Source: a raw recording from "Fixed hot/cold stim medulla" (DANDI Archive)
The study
The authors image calcium by two-photon microscopy in live larval zebrafish while the water flowing past them is warmed and cooled, to ask how neurons of the medulla represent hot and cold stimuli.

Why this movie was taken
It is one of many recordings; optical planes through the hindbrain were recorded one after another, each during its own run of the temperature sequence. This is plane index 16 of fish 91 (6 days post fertilisation, nac -/-; Elavl3-H2B:GCaMP6s), aimed at the medulla; neighbouring regions may be included. Each small spot is a neuronal nucleus, brighter when its neuron is active. One grey panel covers 0-1068 s in 171 frames, each a 6.3 s average of 15 raw frames, so fast events are blurred. Pixels are 0.893 µm. Smoothing 1.3 px, fixed contrast, gamma 0.75; no motion or bleaching correction. The focal plane can drift, so brightness changes may not all be activity; speckle is photon noise. The view may be rotated or mirrored. Approximate stimulus: start 24.6 °C; cooling 30-79 s (to 19.3); warming 79-107, 139-168 and 195-225 s (to 32.6); cooling 310-415 s (to 19.0); warming 499-546 and 628-667 s (to 31.3); cooling 732-812 and 869-925 s (to 18.7); warming 970-1009 s (to 27.3); brief cooling, then warming from 1052 s (to 28.3).

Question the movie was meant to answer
Does fluorescence of neuronal nuclei in this plane change with water temperature, and if so, where and when?

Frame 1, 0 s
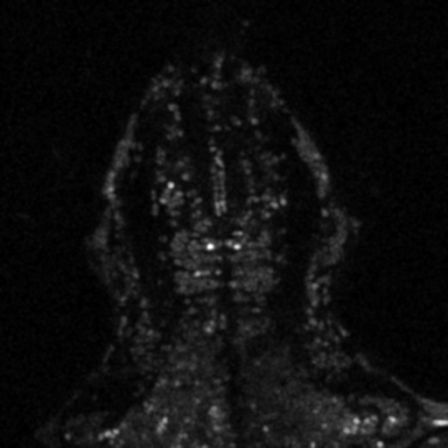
The medulla, the caudal hindbrain, links sensory input to swimming, and here its neurons carry GCaMP6s in their nuclei. When a neuron fires, calcium enters the cell and spreads into the nucleus. The reporter then brightens and fades over seconds, so each spot gives a slow readout of activity. In larval zebrafish, heat is known to be sensed by trigeminal and other somatosensory neurons whose axons enter the hindbrain. Circuits there turn temperature and its rate of change into signals that can adjust swimming. Repeated cooling and warming will test whether cells here follow warmth, cold or the change itself, and whether they adapt.

The fish is now at about 24.6 °C, before the first cooling, so this is baseline. The nuclei form two roughly mirror-image halves beside a midline, with columns along the axis and transverse bands. The bands lie only about 15 µm apart, probably too closely for one per hindbrain segment, so they may be sheets of cell bodies separated by fibres; the wider nucleus-poor zones are probably neuropil and fibre tracts. Most nuclei are dim, consistent with low activity. A pair flanking the midline stands out, with a few bright cells farther lateral and in the broad end of the tissue. These may be spontaneously active or simply express more reporter; one frame cannot tell.

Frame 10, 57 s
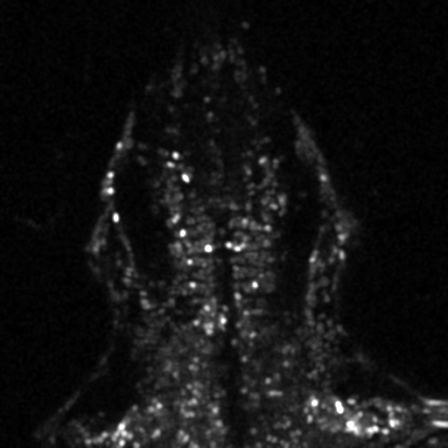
Scattered groups of hindbrain neurons become active during the first cooling, as expected if cold or falling temperature drives part of this circuit. Between about 38 and 50 s, 8 to 20 s after cooling began, nuclei brighten in the broad end on both sides, in a cluster beside the midline just beyond the banded region, and in a roughly mirror-image pair within the bands. Most stay bright or strengthen by 57 s, while neighbours remain dim and in place, so this looks like selective calcium entry, not a shift of plane. The delay may combine the gradual cooling with slow nuclear calcium and reporter kinetics. Swimming or arousal evoked by cold, or spontaneous activity, could also contribute.

The plane shifted before 13 s, so 13 to 25 s is a better baseline than 0 s. Several lateral-edge nuclei and the midline-flanking cells were already bright then, so cooling did not switch them on.

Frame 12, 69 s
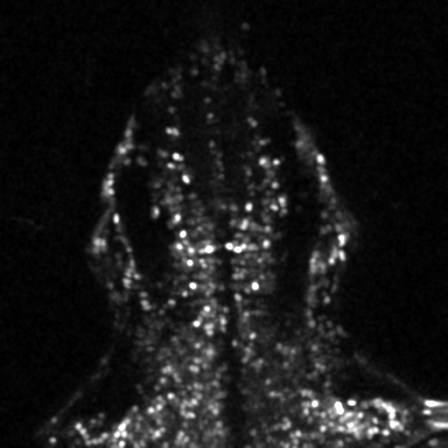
Cooling now recruits neurons across the hindbrain, step by step rather than in one flash. Nuclear calcium in the broad end is about 1.6 times its pre-cooling level at 57 s, 1.9 times at 63 s and 2.4 times at 69 s. Over the same steps a transverse row flanking the midline, the lateral columns of the narrower end and scattered broad-end cells join. The mirror-image pair within the bands stays bright in place. The midline cluster is mixed, with one cell fading as a neighbour strengthens.

Nuclei in the bands hold their positions without smearing, so most of this is probably calcium entry. The plane does slide slowly as the water cools, so cells that appear or vanish along the lateral edges are less certain. Refocusing cannot be the main cause: the same cooling roughly doubles broad-end brightness in two other planes of this fish and in two other fish, one of which lacks this temperature-linked drift.

Cold-sensing afferents could drive the recruitment, with swimming or arousal adding to it. Cold may also act directly on brain cells: stronger cooling, to 11 °C, raised calcium throughout the larval hindbrain within about half a minute (PMC8996001).

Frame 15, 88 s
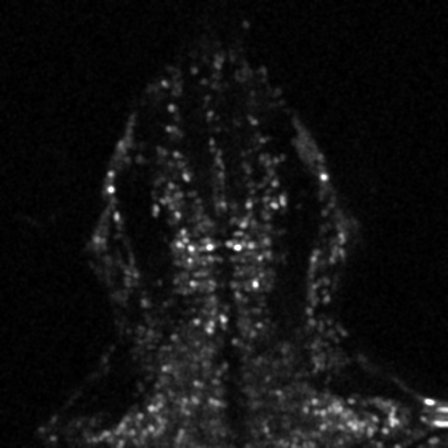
The broad activity peaks as cooling ends and starts to subside as the water warms again, as expected if falling temperature or cold itself drove these neurons. The broad end reaches about 2.6 to 2.8 times its pre-cooling level at 75 s, four seconds before the turn at 79 s, and the transverse row flanking the midline gains cells on both sides. By 88 s, 9 s into warming, the broad end has lost nearly half its brightness and the row and columns are weaker. Slow clearance of nuclear calcium could give such a trailing fade, so the cells may have stopped firing earlier.

The cells have also shifted slightly, and the lateral-edge pattern changes again, so a small part of this dimming may be focal. The mirror-image pair now splits: one partner has clearly dimmed by 88 s while the other stays bright, so the pair is not a uniform cold signal. One midline-cluster cell dips at 75 s and is brighter again at 82 to 88 s, but it was already strongly active during cooling from about 44 s, so its return is no evidence of a response to warming.

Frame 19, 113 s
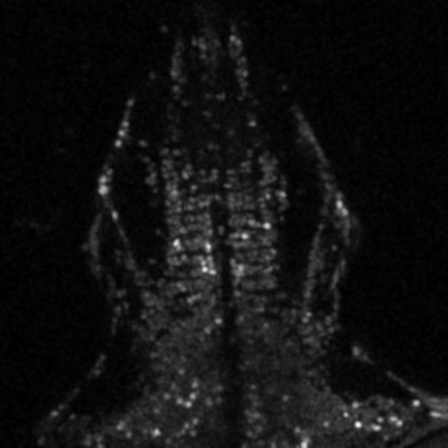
The cooling-associated activity dies away during the warming ramp, and the optical plane then moves into different cells. At 94 s nuclei still sit almost where they were, yet the transverse row, the remaining bright partner of the mirror-image pair and the midline cluster have all dimmed. This early fade probably reflects real calcium decline as firing stops and the slow nuclear signal clears. The broad end is nearly back to its pre-cooling level by 100 s.

From 101 s the hindbrain is cut at another depth: transverse bands sharpen and extend, paired columns appear at the narrow end, and the lateral edges are redrawn. This gradual shift may come from thermal expansion of the preparation or a slow body movement. Paramedian nuclei within the bands brighten from 101 to 113 s, first one cell, then a small group, with others farther lateral. They could be warm-responsive, or active cells newly brought into focus. The coming hold and further warming steps can test them.

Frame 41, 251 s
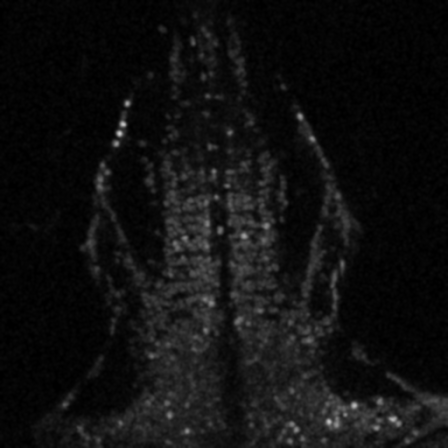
Two compact clusters flanking the midline fire after the fish is warmed out of the cold, then fall quiet as heating goes on. The small paramedian group of 113 s grows into matching clusters on both sides by 119 s, strongest from then until 132 s, 12 to 25 s after the ramp ended. By 151 s both are below half their peak, although the water is heating again. The depth then is close to that at 119 s, so calcium has probably fallen rather than the cells leaving focus. Slow integration of warming, relief from cold, or arousal could explain the rise. The clusters do not regain this brightness during the ramps to 29.8 and 32.6 °C, which argues against a steady warmth signal.

A second, mostly one-sided group within the bands lights up late in the last ramp, from 207 s, peaks at 214 s and has faded by 232 s. Heating rate, intermittent swimming or arousal could drive it. Few cells remain bright by 251 s in the hottest hold.

The view at 182 s shows other cells and then reverts by 207 s. This reversal follows the brief cooling between ramps by 10 to 20 s, so thermal movement of the preparation is likelier than body movement.

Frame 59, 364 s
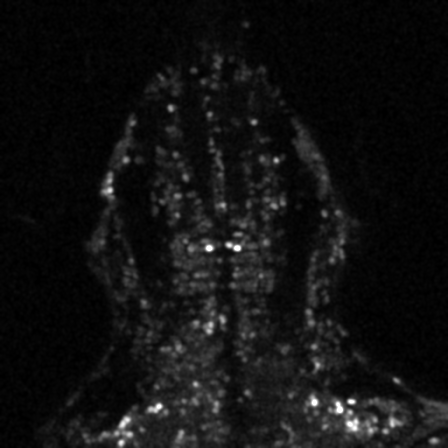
Falling temperature begins to recruit the broad end again even while the water is still warmer than at the start of the recording. From about 351 s, at 27 °C, its nuclei brighten, and by 364 s they reach about 1.7 times their level at a similar depth before the first cooling. That timing points to the drop from the adapted, hot state rather than to absolute cold. The outer cells of the transverse row are still dim.

One paramedian neuron in the bands is bright from about 263 s, during the hot hold, so cold cannot have started its activity. It strengthens by 327 to 346 s as the plane begins to slide, and by 364 s it is joined across the midline by a similar cell and a smaller companion. The same trio was bright at 0 to 25 s, at a similar depth and before any cooling. It is therefore better explained as tonically active or strongly labelled cells coming into focus than as bilateral cold-responsive neurons.

The plane shift itself, with a shorter banded zone and a midline column, roughly undoes the one during the first warming, which favours movement of the preparation linked to temperature change.

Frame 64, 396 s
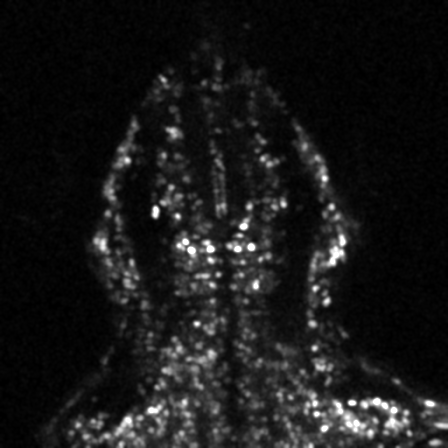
Hindbrain neurons join in step by step as the water cools, with calcium rising on both sides of the midline. Beyond the already bright trio at the midline, the outer cells of its transverse row strengthen from 371 to 377 s, first in one half and then more clearly in both. By 396 s the outer row is more than twice as bright as at 371 s. A cell just beyond the row and one deeper in the bands rise by 377 s, and a lateral cell turns bright by 390 s. The neighbouring bands hold their positions, so much of this is probably real calcium entry.

The same row lit up late in the first cooling, which makes a cold response more credible. The staggered onset suggests differing cold thresholds, though slow integration of cooling, nuclear calcium build-up or arousal remains possible.

The broad end gains about 1.6-fold over these 25 s, the largest change by cell number. A slight focal shift resolves some new nuclei there and loses some narrow-end cells, but other planes of this fish and other fish brighten in the same way at this stage, so most of the gain is probably activity.

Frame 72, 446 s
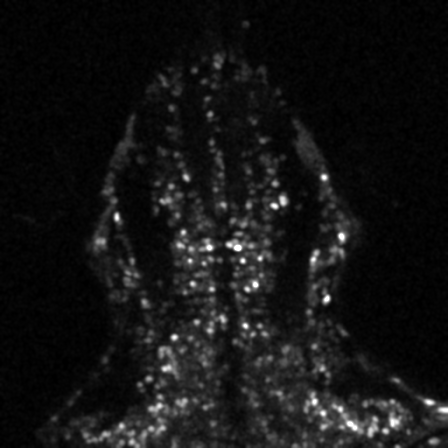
The cold-driven population reaches its peak before cooling ends and then begins to fade, although the water stays cold. The broad end is brightest near 408 s, about three times its level before the first cooling, at about 20 °C. It has lost roughly 40% by 446 s. The transverse row remains bright on both sides at 427 s, 12 s after cooling stops, but its outer members have lost about half by 446 s. Late in the ramp more cells join deeper in the bands: a lateral one by 402 s and one in the opposite half by 415 s. One cell beside the midline and one deeper in the bands remain bright through 446 s, though high resting reporter is not excluded.

This course suggests drive by falling temperature, or adaptation to cold, smoothed by slow calcium clearance; waning arousal would look similar. The plane begins to move after the ramp, redrawing the lateral edges between 427 and 440 s, so single losses are ambiguous. Yet the outer row at 446 s is still brighter than at a similar depth at 371 s, and the broad end declines alike in other planes of this fish and in other fish. The movement itself looks like slow relaxation after the temperature stopped changing.

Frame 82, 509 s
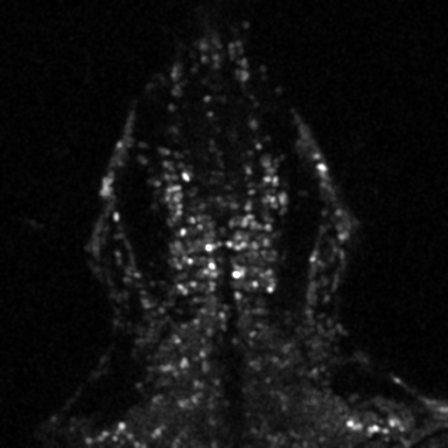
The cold hold brings no uniform sustained response: the broad end falls back towards rest while neurons in the bands diverge. Broad-end calcium declines steadily from 452 s and is within about 10% of its level before the first cooling by 509 s, with the water still near 19 °C. Other planes of this fish and two other fish show the same decline, so much of it is probably adaptation rather than focus.

One row cell beside the midline stays very bright throughout, but it was also bright before any cooling. Its partner across the midline weakens from 459 s and no longer stands out by 477 s, and the cell deeper in the bands proposed as a sustained cold candidate also fades. The slowly sliding plane may contribute to these losses.

Meanwhile a paramedian neuron appears by 459 s and brightens, joined by 490 s by one opposite and one farther lateral; this neighbourhood becomes about twice as bright as at a similar depth at 12 s. Warming starts only at 499 s, so heat cannot have started them; delayed cold drive, spontaneous firing or arousal might have. Ten seconds into warming, the paramedian cell is slightly brighter and no new group has clearly lit up, though slow nuclear calcium could hide an early response.

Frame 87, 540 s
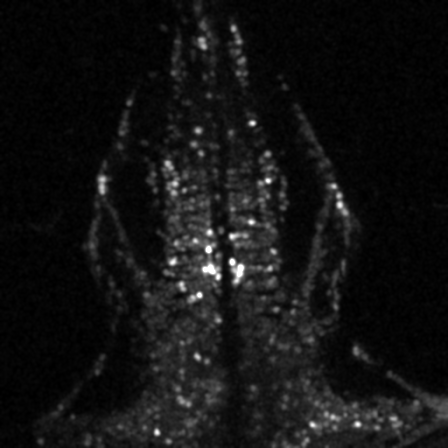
Two compact clusters flanking the midline within the bands raise their nuclear calcium during warming. Little changes through 521 s. By 528 s, nearly 30 s into the ramp, several nuclei in one half light up together, and the opposite cluster grows around the spot where a row cell was already bright. Both are larger and brighter by 540 s, far outshining nearby cells. This fits bilateral warm-driven neurons with slow nuclear calcium, though relief from cold, swimming or arousal could also recruit them.

From 528 s the bands also extend toward the narrow end, the midline gap lengthens and the lateral edges are redrawn, so the plane is moving again. Refocusing alone is unlikely to explain the clusters, because the same places seen at similar depths in the earlier hot hold were only about a quarter as bright. Matching clusters also lit at 119 to 132 s, after the first warming out of the cold, and stayed much dimmer through the hotter steps. The repeat favours a response to warming from cold over a signal of high temperature. A lateral column cell flares at 528 s and fades by 540 s, unlike the clusters, so it may be only briefly active or in focus.

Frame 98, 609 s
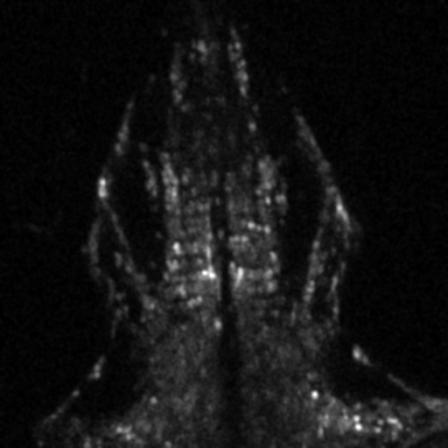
The paramedian clusters slowly lose nuclear calcium during the warm hold without falling fully silent, as expected if warming out of cold or arousal drove them and the drive then faded. They are still bright at 553 s, just after warming ends at 546 s, with more cells lit along the midline. They dim through 578 and 584 s, recover a little by 590 s, and by 603 s have lost a third to a half of their peak. Even then they are two to three times brighter than the same places at a similar depth in the hotter hold at 251 s. This supports activity that decays after the change, and argues against a signal that simply grows with warmth.

The plane shifts at 553 to 565 s and only partly returns. Two neurons toward the narrow end flare at those times and then fade, so they are ambiguous. By 597 s a lateral band cell and a short row in the opposite half brighten in stable surroundings, perhaps through delayed or spontaneous firing.

At 609 s nuclei smear lengthwise: the tissue probably moved during averaging, possibly in a swim attempt, so brightness here is unreliable.

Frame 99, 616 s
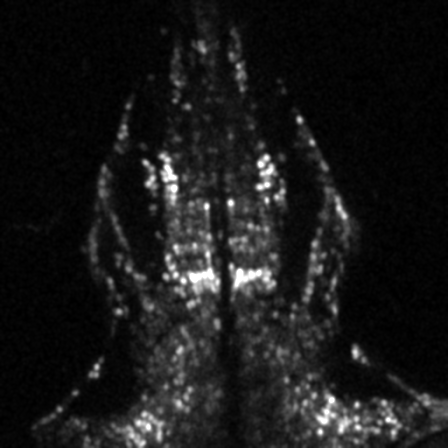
Hindbrain neurons in both halves fire together in a brief, bilateral burst during the steady warm hold, probably linked to a swim attempt or arousal. Within one 6 s step after the smeared frame at 609 s, a transverse row lights up across both halves, more than three times brighter than at 603 s. The lateral columns at the narrow-end edge of the bands rise about fourfold, the broad end doubles, and a mirror-image paramedian pair also brightens. The bands, the short row in one half and the lateral edges stay in place. Refocusing after the movement sharpens the spots, but cannot easily explain so large, widespread and selective a gain, so calcium probably entered these nuclei.

The next warming begins only at 628 s, so no new temperature ramp triggered this, although prolonged warmth could have provoked it. Two other planes of this fish show no such event at this time, while another fish bursts similarly about 20 s earlier, so it is probably spontaneous. This is not the row recruited by cooling: it lies some 25 to 30 µm nearer the broad end, level with the paramedian clusters. The burst therefore does not weaken the case for the cold row, but it shows that neighbours of the clusters can be recruited without any thermal ramp.

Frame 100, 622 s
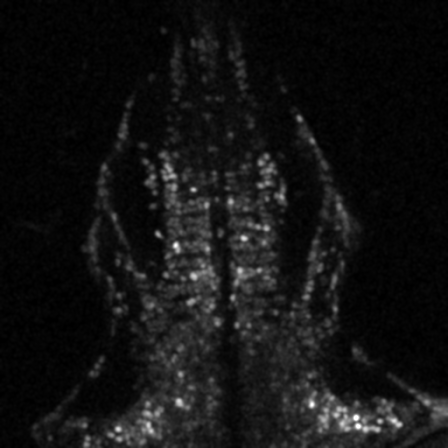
The burst collapses within one 6 s step, before the next warming begins, so the system is not holding a sustained response to warmth. The transverse row drops close to its level before the burst. The lateral columns lose about four fifths of their gain and the broad end about half; the mirror-image paramedian pair also dims but can still be recognised in place. This is consistent with calcium clearing after brief firing.

The row's fall is steep for slow nuclear GCaMP6s and steeper than in the other groups. A short displacement during the bright interval may have exaggerated its peak, as the smearing just before suggests. By 622 s, however, the bands have returned to nearly the same layout as just before the burst, so no lasting change of depth accounts for the loss. A swim attempt could cause both the movement and the activity.

A few isolated band nuclei still stand out, including one paramedian and one more lateral in opposite halves. The lateral one was already bright at 597 s, so it did not need the burst to become active.

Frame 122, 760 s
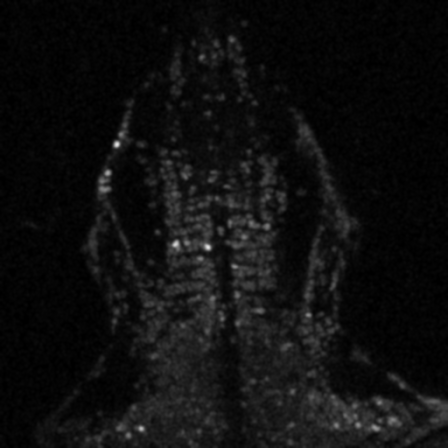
Few hindbrain neurons stay active through the second warming and hot hold, and cooling has not yet recruited a broad population. A lateral band neuron already bright at 622 s keeps high nuclear calcium throughout, apart from an uncertain match while the plane moves at 691 s. Its independence from temperature suggests tonic firing or strong reporter expression. Several neighbours and a paramedian cell flare at 647 to 653 s, during warming and mainly in one half, then fade or leave the plane by 666 s. The large bilateral clusters of the previous warming do not return: as the plane passes through matching depths at 645 to 658 s, those places are less than half as bright as at 540 s. This ramp began near 25 °C rather than 18 °C, so warming may need to start from the cold to recruit them.

The bands redraw by 666 and 691 s but largely return by 716 s, while the water is still hot. The movement thus follows temperature change and then relaxes, rather than following temperature itself.

A second paramedian neuron appears by 735 s and is brighter at 760 s. It occupies the same place as the cell that appeared in the first hot hold at a similar depth, so focus or steady brightness explains it better than cold. The transverse row is still quiet 28 s into cooling.

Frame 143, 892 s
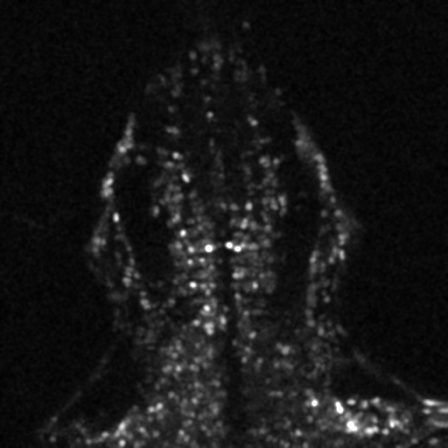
Cooling recruits hindbrain neurons in two waves, a weak one as the water falls from hot to about 26 °C and a stronger one below 24 °C. In the first, the midline cluster beyond the bands and scattered broad-end cells rise by 798 to 804 s, the broad end by about 1.4-fold. They weaken by 829 to 848 s. The plane is steady from about 808 to 833 s, so this decline suggests adaptation once cooling slows. By 892 s, 23 s into renewed cooling, many more nuclei brighten in the bands and broad end, more strongly in one half. Arousal or a tilt could contribute, since the plane shifts again.

The paramedian neuron seen at 760 s brightens by 779 s, and a partner and companion join across the midline by 804 s, then stay bright through the 812 to 869 s hold. They form the trio seen in the previous long cooling, but the trio was also bright at 0 to 25 s and appears whenever the plane returns to this depth. Its persistence therefore says little about cold drive.

The lateral neuron I called tonic fades by 779 s; the plane is sliding then, so it may have left focus rather than fallen silent.

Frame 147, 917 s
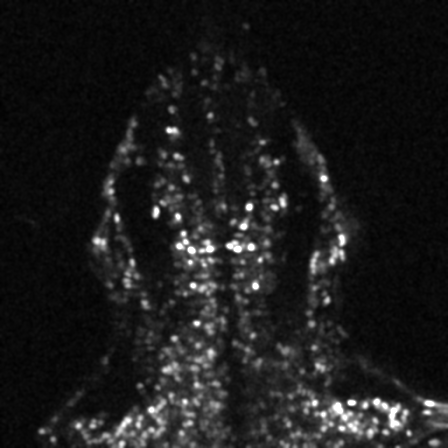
Falling temperature now recruits the transverse row flanking the midline, which extends outward from the trio that was already bright. By 898 s a lateral neighbour brightens in one half; by 905 s others join on both sides, and by 911 to 917 s the row is a nearly symmetrical bright chain. A neuron deeper in the bands strengthens by 898 s, matching one already bright across the midline. Lateral cells toward the narrow end follow at 911 s.

The bands hold their positions and the rise is stepwise, without smearing or sudden collapse, so calcium entry is likelier than displacement. The same row was recruited late in two earlier coolings, which makes a cold response credible, though arousal remains possible. The stagger may reflect differing thresholds or slow nuclear calcium build-up.

The response is not uniform: a cell beside the midline just beyond the bands fades while cooling continues. The broad end brightens about 1.5-fold in the same 25 s, reaching about two and a half times its level at the start of the recording. Nuclei there partly change, suggesting a slight focal shift, but two other planes and two other fish brighten alike in this cooling, so most of this gain is probably activity too.

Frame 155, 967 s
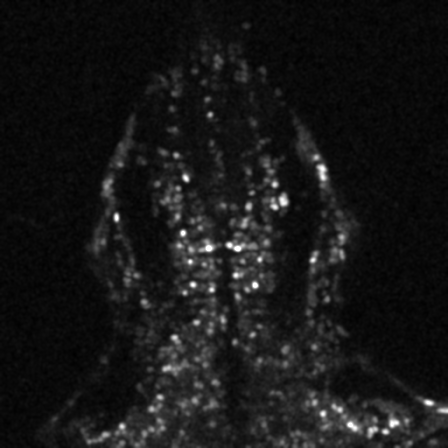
The cold-recruited population fades after cooling ends at 925 s, although the water stays cold. The transverse row keeps high nuclear calcium through 949 s, but by 961 to 967 s its outer members have lost about half their brightness on both sides. They are still roughly twice as bright as at a similar depth near 25 °C at 808 to 833 s, so some cold drive or uncleared calcium remains. The broad end falls by over a third between 917 and 967 s; other planes of this fish and two other fish decline as well. The bands keep their layout, so these cells probably follow falling temperature or adapt, with slow nuclear calcium delaying their fade. Waning arousal could also silence them, and slow focal drift contributes.

The trio beside the midline remains bright, but it was also bright at this depth without cold, so its persistence is weak evidence for a sustained cold signal. One bright neuron deeper in the bands also persists, with a dimmer match opposite; it was not bright at this depth at 25 °C, so it is the better candidate.

A paramedian neuron brightens by 961 s, and a lateral one toward the narrow end by 949 s. Both precede warming at 970 s, so heat did not start them, though refocusing might have.

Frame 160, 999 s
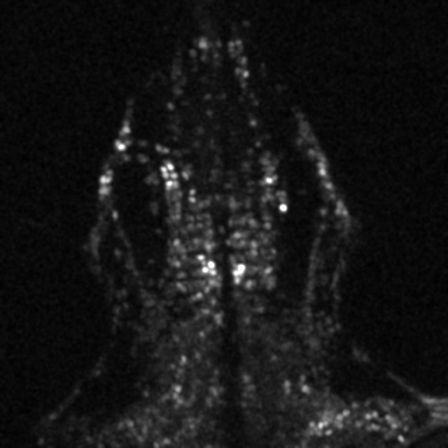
The hindbrain switches from cold-associated to warming-associated activity. The neurons deeper in the bands lose nuclear calcium by 980 s, 10 s into warming, while still in place, as expected if their drive ends when cold is relieved. The midline trio dims too, with one member standing out at 986 s and none by 999 s, but the plane is moving and the trio is about as dim at these depths in other conditions, so focus can explain its loss.

Paramedian clusters then brighten on both sides of the midline, faintly by 986 to 993 s and sharply at 999 s, with a lateral-column group and a far lateral cell. At 999 s the clusters are three times or more as bright as the same places at a similar depth at 326 to 338 s, so most of this surge is probably calcium entry, perhaps with arousal or a swim attempt.

Matching clusters lit after the first warming (119 to 132 s) and about 30 s into the 499 s ramp, both of which also began near 18 to 19 °C. They did not light in the 628 s ramp from about 25 °C, although the plane passed through matching depths. They may therefore respond to warming out of cold.

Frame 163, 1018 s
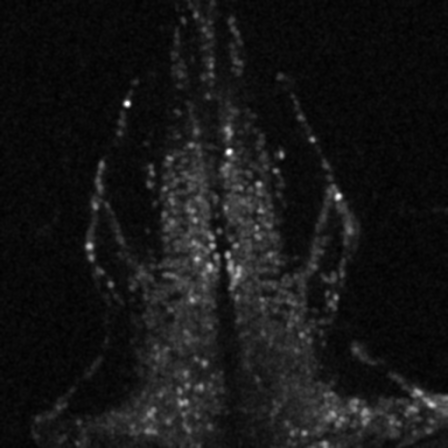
The paramedian clusters fade over about 20 s, so their warming-associated activity is not sustained. By 1005 s, with the water still warming until 1009 s, both clusters dim but remain recognisable, about twice as bright as at the same depth earlier in the heat, and the lateral-column group weakens. This is consistent with calcium clearing as a brief drive or arousal ends. The far lateral cell nearly vanishes in one 6 s step, fast for nuclear GCaMP6s, and the bands change, so that cell probably left focus.

Between 1005 and 1011 s the plane makes its most abrupt jump of the recording: the bands extend far toward the narrow end and nuclei blur, suggesting a movement of the fish, perhaps a swim attempt, on top of the slower thermal drift. Several paramedian cells shine in one half, then dim by 1018 s as the new layout mostly holds, consistent with fading activity, though refocusing contributes. A cell beside the midline near the narrow-end edge of the bands stands out at 1018 s; one frame cannot separate firing from arrival in focus.

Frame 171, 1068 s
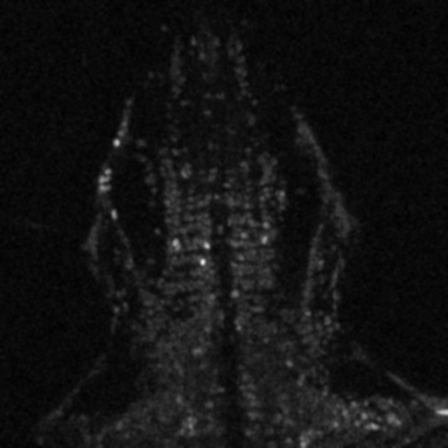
The hindbrain falls quiet during the mild warm hold, so the warming-associated activity is probably transient. The paramedian cells still bright at 1018 s fade by 1024 to 1037 s while the bands keep their layout, consistent with firing ending and nuclear calcium clearing. The cell beside the midline near the narrow-end edge is still bright at 1024 s and has faded by 1037 s in similar surroundings, so it was probably briefly active rather than merely refocused.

From 1049 s the plane shifts, and by 1062 s the bands are shorter. A lateral and a paramedian neuron then stand out in one half, in places that were also bright at this depth in the hot holds, so refocusing is likely. By 1068 s a second paramedian cell brightens beside them; the layout is still changing from frame to frame, so calcium entry and refocusing cannot be separated.

The bilateral clusters have not returned 16 s into this warming. They previously took about 30 s, and they did not light in the other warming that began near 25 °C, so the recording ends too early to test them. Recruitment during cooling remains the best-repeated temperature-linked pattern here, with arousal and a direct effect of cold unresolved.

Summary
In larval zebrafish, somatosensory axons carry temperature signals into the hindbrain, where circuits can adjust swimming. Here nuclear GCaMP6s reports neuronal calcium, with seconds of delay. The dominant event is broad recruitment by cooling: the broad end and the outer cells of a transverse row flanking the midline brightened in all three strong coolings, the broad end to 2.6 to 3 times its starting level (peaks at 75, 408 and 917 s), then declined while the water stayed cold. Compact paramedian clusters lit after the three warmings that began near 18 to 19 °C (119-132, 528-553 and 999 s) and faded, but not at 628-667 s, from about 25 °C. A midline trio was bright whenever the plane reached its depth, even before any cooling. A bilateral burst at 616 s, in steady warmth, followed tissue movement and involved a different row from the cold one. Throughout, the plane slid back and forth with recent temperature change, relaxing over about 90 s, so single cells often entered or left focus.

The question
Yes, for groups of neurons. Fluorescence rises with cooling in the broad end and outer row, passing half of its rise at about 21 to 22 °C. It began to rise at about 27 °C when cooling came from the heat, so the fall from the adapted temperature matters as well as the level. Two other planes of this fish and two other fish show the same broad-end rise, including one fish without this temperature-linked drift, so focus is not the main cause. The paramedian clusters rise transiently after warming out of cold; at matched depths in the hot holds the same places are far dimmer. The hot hold itself shows few active cells (251 s). The trio's brightness cannot be called a cold response. Arousal, swimming and direct effects of cold remain unseparated: stronger cooling, to 11 °C, raised calcium widely in the larval hindbrain (PMC8996001).

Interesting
1. Cold recruitment adapts. The broad end lost about 40% within 40 s of its peak at 408 s and was near rest by 509 s, still at about 19 °C, and the outer row faded by 967 s. Neurons may report the fall rather than the level. Confidence is moderate, since it repeats across planes and fish. Cooling at several rates to one end temperature would test it.

2. Paramedian clusters surged in the three warmings starting near 18 to 19 °C but not in the one from about 25 °C, so they may signal relief from cold. Confidence is low to moderate: one failed ramp, one fish. Identical ramps from several starting temperatures, with depth corrected, could test it.

3. Smearing at 609 s preceded a bilateral burst at 616 s without a temperature change, absent at that time in two other planes of this fish; another fish burst similarly about 20 s earlier. Some neurons probably follow swim attempts or arousal, which could add to apparent thermal responses. Tail or fictive-swim recording during imaging, repeated in paralysed fish, would separate motor activity from displacement.

